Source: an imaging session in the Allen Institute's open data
# Somatostatin cells in visual cortex: eye position reshapes which pictures they prefer, and running scales how strongly they respond

A somatostatin cell is often pictured as a broad averager, which sums the activity of a wide patch of cortex and returns inhibition in proportion. Such a cell might be expected to care little about exactly where a familiar picture falls on the retina. The ten somatostatin cells recorded here cared a great deal. One ordinary eye movement could triple a cell's response to an unchanged picture, or roughly halve it, by the very next flash. Seven of the ten had one favourite picture when the eye pointed one way and another when it pointed the other way.

Running acted differently. It left each cell's preferences nearly intact, multiplied its calcium responses almost threefold, and let go within a second of the mouse stopping. Beside these two effects of the animal's own movements, the event it had been trained to detect, a change of picture, made a smaller difference, clearest when the mouse stood still.

## The circuit and the experiment

Other work has established the outline of the circuit. Somatostatin (Sst) cells are inhibitory neurons, many of which contact the dendrites of excitatory pyramidal cells. They collect input from wide regions of cortex and tend to prefer large stimuli (Adesnik and colleagues, 2012). The synapses that excite them briefly strengthen with repeated use, so sustained activity recruits them well. They inhibit, and are inhibited by, a second class of interneuron, the VIP cells.

These ten cells lay 275 micrometres deep in the primary visual cortex of a five-month-old male mouse, at about the level of lower layer 2/3. They carried the calcium indicator GCaMP6f. A response below means the percentage by which a cell brightened after a flash, an indirect measure of firing. Bracketed ranges are 95% confidence intervals.

The mouse had seen the same eight natural pictures in 49 earlier sessions and had been trained to lick when the picture changed. This was its first passive session with them, with no spout and no reward. For an hour, pictures flashed for a quarter of a second every three quarters of a second. There were 4,618 flashes, 354 changes of picture and 184 omitted flashes. Five minutes of grey screen came before and after, and ten showings of a 30-second film ended the session.

The head-fixed mouse was far from idle. It ran during 58% of flashes, in 286 separate bouts, and made about 730 saccades, the quick jumps of the eye. Most were horizontal, and four in five came while it was moving. This gave hundreds of natural experiments in which the pictures stayed the same and the animal changed.

All ten cells responded to the flashes, brightening by 4 to 10% on average and reaching half their peak 85 to 145 milliseconds after onset. They partly agreed about the pictures: the best one drove the group about four times as strongly as the worst.

## A cell's favourite picture depends on where the eye points

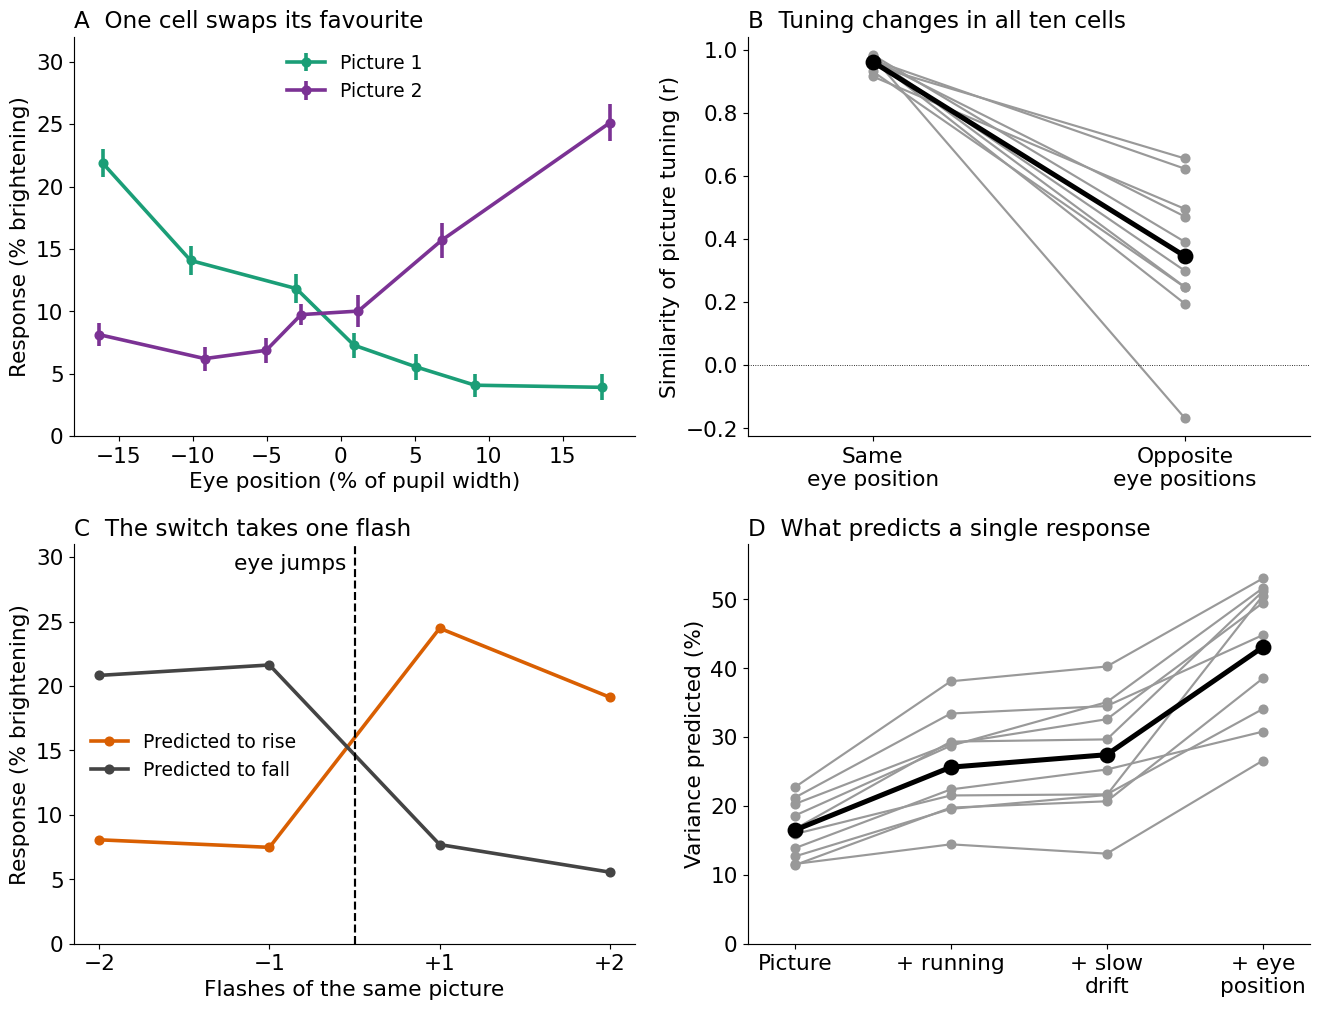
Panel A shows one clear example, during running. As the eye moved across its range, this cell's response to one picture fell from 22% to 4%, while its response to another rose from 8% to 25%.

Every cell changed its tuning. With the mouse running and the eye in the same third of its range, a cell's pattern of responses to the eight pictures was almost perfectly repeatable, with a mean correlation of 0.96 between separate sets of flashes. Between the two outer thirds, which lay about one typical saccade apart, the correlation was only 0.35 (panel B; grey lines are cells, black is the mean). Seven cells switched favourite in both sets of flashes.

The switch was immediate. On 126 occasions the eye jumped during the grey gap between two flashes of the same picture, while the mouse kept running or stayed still. A cell's dependence on eye position, measured at other times, predicted how its response would step (correlation 0.64, against −0.05 one flash earlier). A clear step was predicted in about a third of cases. Predicted rises took responses from about 8% to 25%, and predicted falls from 22% to 8% (panel C). Calcium left over from the previous flash exaggerates the fall, which is nearer a halving once that is allowed for.

Picture identity alone predicted 16% of the flash-to-flash variance in held-out responses. Running raised this to 26%, and slow drift over the hour to 27%. Eye position raised it to 43%, with an improvement in every cell (panel D). Pupil size, or eye positions taken from the wrong times, added nothing, and displacement of the brain added only two points. The effect also survived full subtraction of the glow from surrounding tissue.

The simplest mechanism is that each cell looks at a limited part of the retina, and a saccade slides a different part of the picture onto it. A general signal about eye position would raise or lower responses to all pictures together. Such a shared effect brought the prediction only to 30%, and in seven cells the same shift of the eye clearly helped one picture and hurt another. The cells partly agreed on which pictures gained (mean correlation 0.36), as neighbours with overlapping views should. Receptive fields were not mapped here, nor eye movements calibrated in degrees, so this remains an inference and does not show that the fields are small. It agrees with the finding that Sst cells are sensitive to how well a grating is centred on them (Dipoppa and colleagues, 2018).

The group's signature of a picture therefore moved with the eye, even after 49 sessions of experience. With the eye to one side, the ten cells identified which picture was showing on 64 to 73% of running flashes, where chance is 12.5%. Read with the code that held on the opposite side, they managed 23 to 29%. Yet the pictures stayed distinguishable: a single code learned across all eye positions identified 60% without knowing where the eye pointed. Each saccade presumably redraws part of the pattern of inhibition these cells deliver.

## Running multiplies the visual response

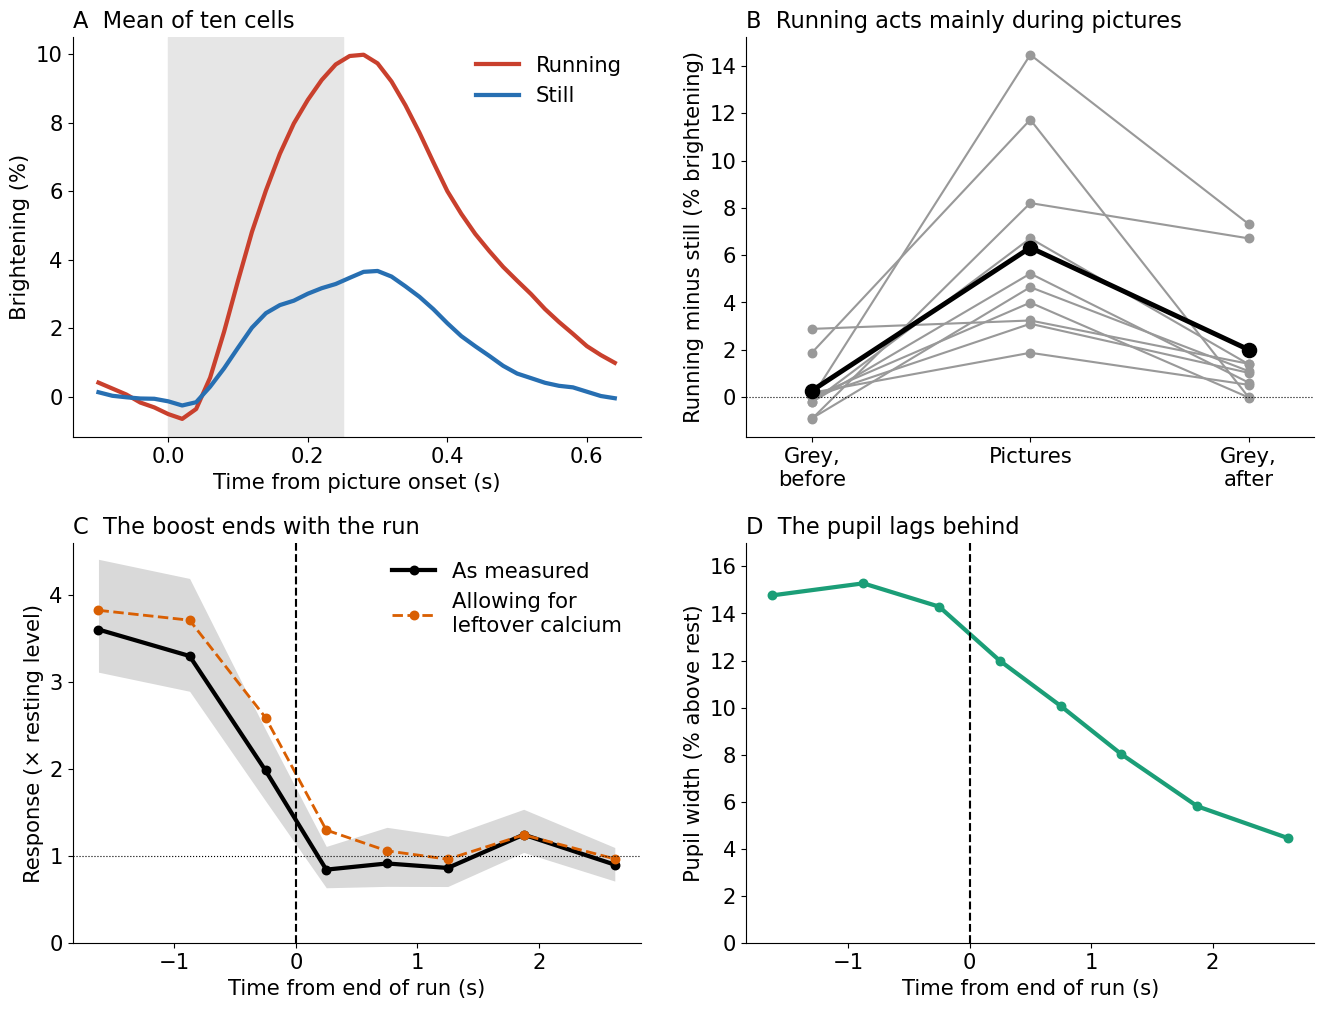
All ten cells responded more strongly during running (panel A shows their mean). For the same picture, eye position and part of the session, the mean response was 8.8% when running and 3.2% when still, a factor of 2.8 (2.6 to 3.1). Single cells ranged from 1.5 to 3.7.

Preferences were preserved, with a correlation of 0.92 between running and resting tuning. A cell's best picture went from 6% to 19%, whereas its worst went only from 0.8% to 1.4%. Speed mattered less than the fact of moving: the factor was already 2.2 at 5 to 10 centimetres per second, and it levelled off at 2.9 above 20.

Running alone did little (panel B). It raised mean brightness by 6.4% during the pictures, but by 0.2% during the first grey period and 2.0% during the second. Six cells produced no detectable calcium transient in nearly ten minutes of grey screen, although the mouse ran for most of that time. Two cells were exceptions. They brightened by about 7% during runs in the second grey period, having ignored running in the first. The session cannot say whether the hour of pictures or a change in the animal's state caused this.

Running also shakes the brain, but that explains little of the boost. At matched sideways displacement of the brain the factor was almost unchanged, and every cell kept a boost. Movement in depth was not measured.

An influential model holds that running excites VIP cells, which silence Sst cells and so release pyramidal cells. These cells did the opposite, as other studies have found when a visual stimulus is present (Pakan and colleagues, 2016; Dipoppa and colleagues, 2018). The second of those studies also saw running excite most Sst cells on a grey screen, which was barely evident here. These cells may sit below threshold on a blank screen, or fire too weakly for the indicator to report. Running would then strengthen their visual input, or bring them closer to threshold, and the effect would show mainly when a suitable picture arrives.

## The boost follows movement more closely than it follows the pupil

Running and arousal usually go together, but this mouse's many short bouts pulled them apart. The boost was largely present in the first three quarters of a second of a run. Runs often began with a saccade, but even without one responses were already about 2.5 times the resting level. The boost faded as the mouse came to a halt, and in the first second after a stop responses were back to 0.9 times the resting level (panel C above). Allowing for calcium left over from earlier flashes gives a slightly slower return, to 1.3 in the first half second and 1.1 in the next. The pupil meanwhile was still 10 to 12% wider than at rest, and it took seconds to shrink (panel D).

The pupil is sluggish, so this lag alone proves little. However, a wide pupil also did little for the cells when the mouse stood still. Resting moments with wide and narrow pupils differed by 12% in pupil width, yet responses differed by a factor of only 1.1 (0.9 to 1.3), or about 1.3 allowing for leftover calcium. During running, a wider pupil went with slightly smaller responses, if anything.

The cells thus behave as if they receive a fast, nearly on-or-off signal of movement. Acetylcholine is one candidate. Cholinergic axons in visual cortex carry an almost binary locomotion signal, although stimulating them boosted responses in layer 5 and not in layer 2/3 (Yogesh and Keller, 2024). In slices from other cortical areas, acetylcholine directly depolarises Sst cells (Obermayer and colleagues, 2018). The link is a guess, and the cells could equally inherit the boost from the pyramidal cells that drive them.

## Some cells answer a new picture, and others answer its repeat

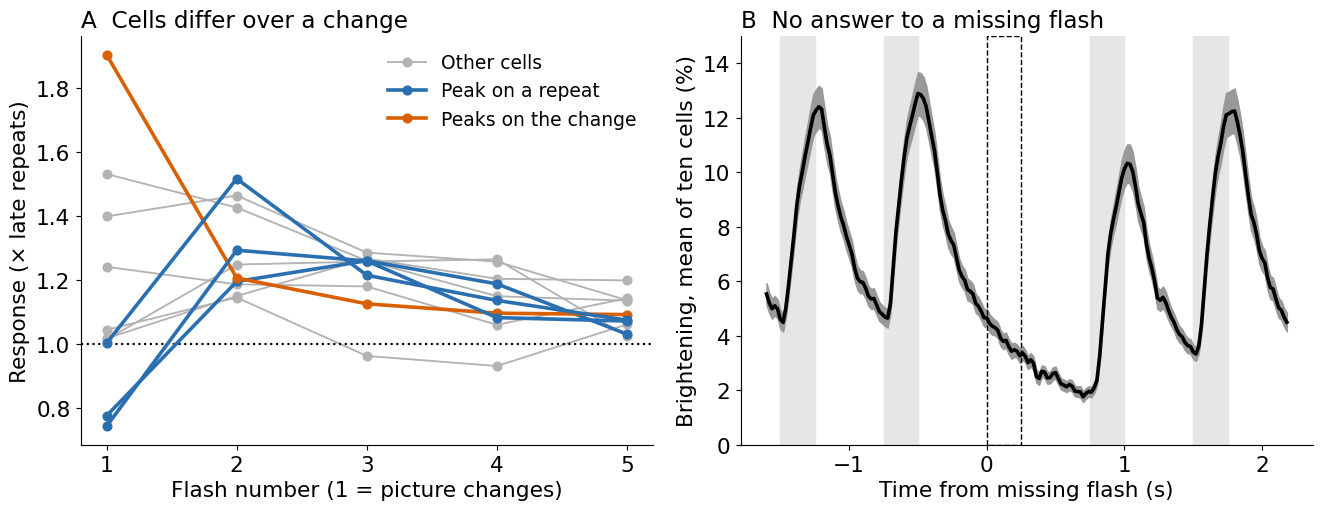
A change of picture raised the group's response by 18% (10 to 26%) over late repeats, meaning the sixth flash onward. The second flash was 29% above late repeats, and by the fifth the excess was 9%. The change stood out more when the mouse was still, at 1.6 times late repeats (1.3 to 1.9), than when it ran, at 1.1 times. The mouse itself barely reacted: neither its speed nor its pupil changed reliably.

The average also hides opposite behaviours among the cells (panel A). Four favoured the change, and the strongest of them responded 1.9 times as much to it and lost most of that advantage by the next flash. Three others were 1.4 to 1.75 times as active on the second and third flashes as on the change. Two of these actually responded about a quarter less to the change than to late repeats, a deficit seen only during running. The contrast between the cells held in both halves of the hour.

Both weakening and strengthening responses are known among Sst cells (Heintz and colleagues, 2022). Each cell may strike its own balance between excitatory neurons that adapt and synapses that strengthen with use. Such strengthening would have to survive half a second of grey screen, and the indicator, which reports more strongly when calcium is already raised, could exaggerate it.

Missing flashes drew no response. Calcium simply kept falling (panel B), and inferred activity was about 1% of that after a real flash. Nor did the cells give a separate response when a picture went off. VIP cells in this task are known to ramp up during omissions of familiar pictures (Garrett and colleagues, 2020). The silence of their Sst partners fits mutual inhibition, but the simple absence of visual drive would also explain it.

## A saccade refreshes the response as much as a new picture does

Beyond moving each cell to a new response level, a saccade gave an extra lift that faded over about two seconds. The first flash after one evoked 1.6 times (1.4 to 1.8) the response to a late repeat of the same picture, seen with the eye already settled at that position. Nine of the ten cells showed the lift, and it persisted in the middle of established runs. Saccades across a grey screen brightened the cells by less than 1% on average.

Against this same steady-eye standard, a real change of picture gave 1.4 times (1.3 to 1.6). This exceeds the 18% above because the eye was steadiest at rest, and because during running half of all late repeats had just been refreshed by a saccade.

An obvious reading is that a shifted picture is new to the retina and reaches inputs that have not yet adapted. That may not be the whole story, since the two cells that held back on a new picture were lifted by half or more after a saccade. A brief signal accompanying the eye movement, or an attempted head movement, may add to the release from adaptation.

## The cells fluctuate together when they are driven

When one cell responded more than usual to a picture, the others tended to do so too, with a mean correlation of 0.28 between pairs. Running, drift and eye position accounted for about a third of this, leaving 0.18, where mismatched times gave less than 0.01. Pupil size and brain motion explained almost none of the remainder. Shared background glow may contribute, since the harshest correction for it left 0.11. On a grey screen the same measure was 0.02 or less, though the cells then had little activity to share.

Nine cells formed one loose group, with a mean correlation of 0.21, in which near neighbours were only slightly more alike than distant pairs. The tenth stood apart, at 0.05, and was also the cell least boosted by running. Overlapping input from pyramidal cells is the likely source of the common fluctuation. The outsider could be a different subtype, but it was unusually bright at rest, so a peculiarity of its labelling is also possible.

## The film drives most cells hardest, but twice they fall quiet together

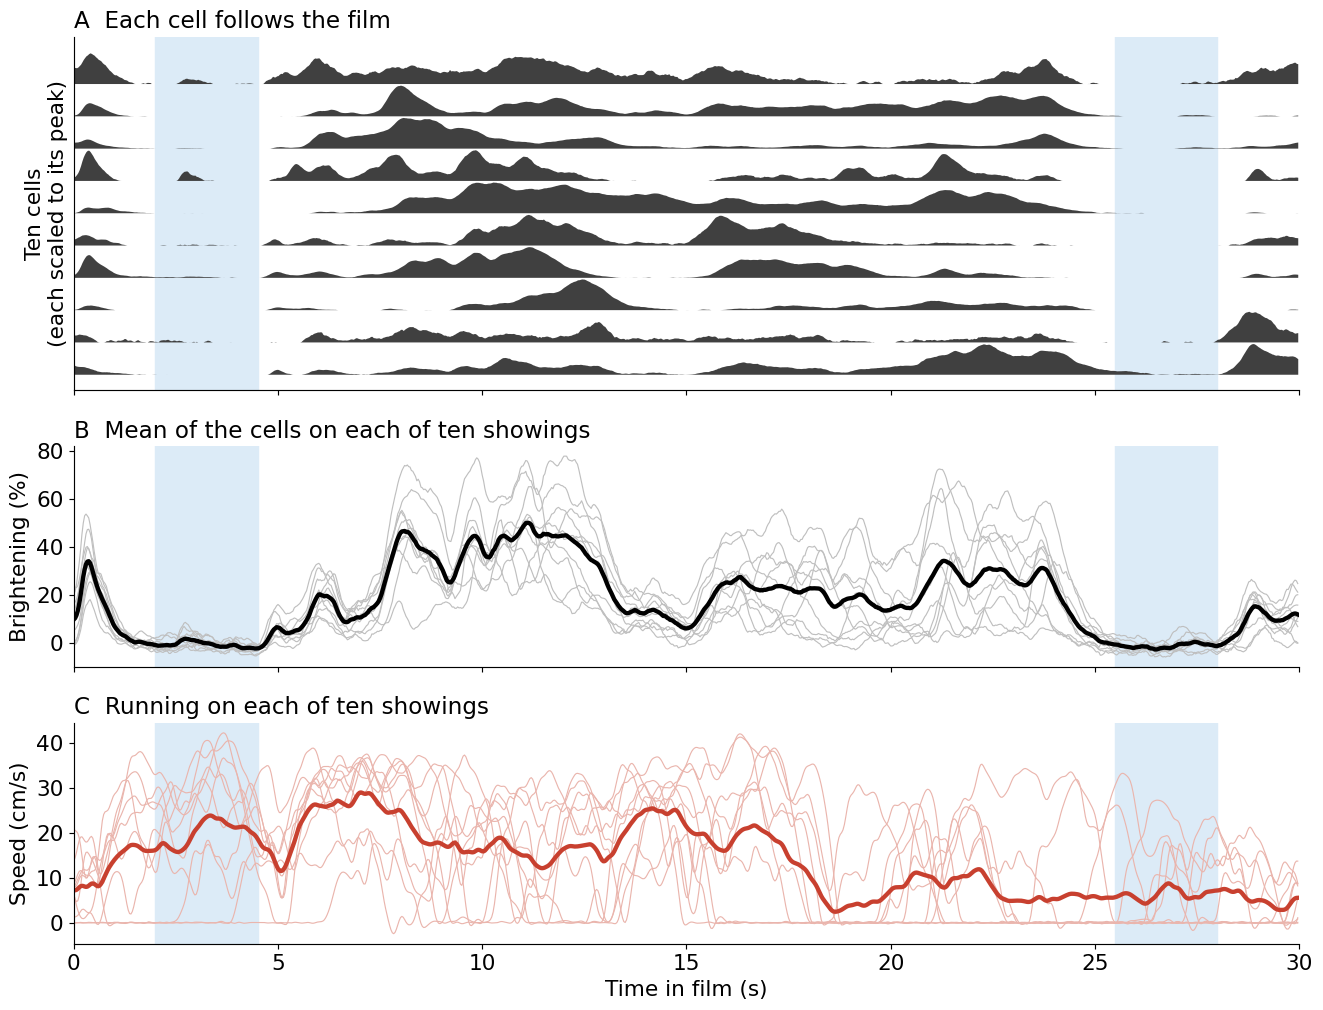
The flashed pictures used only part of most cells' range. Allowing for slow drift, mean brightness during the film stood 17% above the grey-screen level, compared with 5% in the last ten minutes of pictures. Seven cells were at least four times as active. Some of this is expected, because the film had no grey gaps and the mouse ran somewhat more. Yet one cell fell to 0.4 times its earlier activity. It was the cell that most preferred picture changes, so it may need abrupt onsets, or the film may simply have lacked the features it prefers.

Each cell followed its own repeatable course through the film (panel A), with correlations of 0.43 to 0.81 between showings. Twice in each showing, for about two and a half seconds, the whole group fell almost silent (blue bands). Inferred activity dropped to 4% of its film average, about as low as on a grey screen. In the first of these silences the mouse was running at about 20 centimetres per second, so running did not sustain these cells without the right visual content. The film's frames were not available, and it is a guess that these passages offered little contrast or motion to this patch of cortex.

Unexpectedly, the mouse's running also followed the film (panel C). Speed correlated at 0.26 between showings, more than in any of 2,000 time-shifted comparisons. It averaged 20 centimetres per second through most of the first 17 seconds and 7 in the last 11. This did not create the cells' pattern, since average speed and average activity were nearly unrelated (0.09). At the same moments of the film, however, the cells were 1.8 times as active on showings when the mouse ran. A stimulus may therefore reach these cells by two routes, through the retina and by changing what the animal does.

## What this session adds

These are ten cells in one mouse on one day, and quiet Sst cells may have gone undetected. Neither their inputs nor their targets were recorded, so every mechanism above is an interpretation. The indicator is not linear, so the factors describe calcium and may differ for firing. Resting brightness also drifted by a third or more in some cells, which makes the comparison of film and pictures approximate. Without a rewarded session for comparison, the modest change response cannot be attributed to passive viewing.

Within those limits, the session shows Sst activity to be specific and quick to change. The picture and the direction of the eye together shape which cells are recruited, running scales their responses about threefold, and recent history adjusts them by smaller amounts. About a third of what would pass for noise in these cells followed from the mouse moving its eyes and legs.

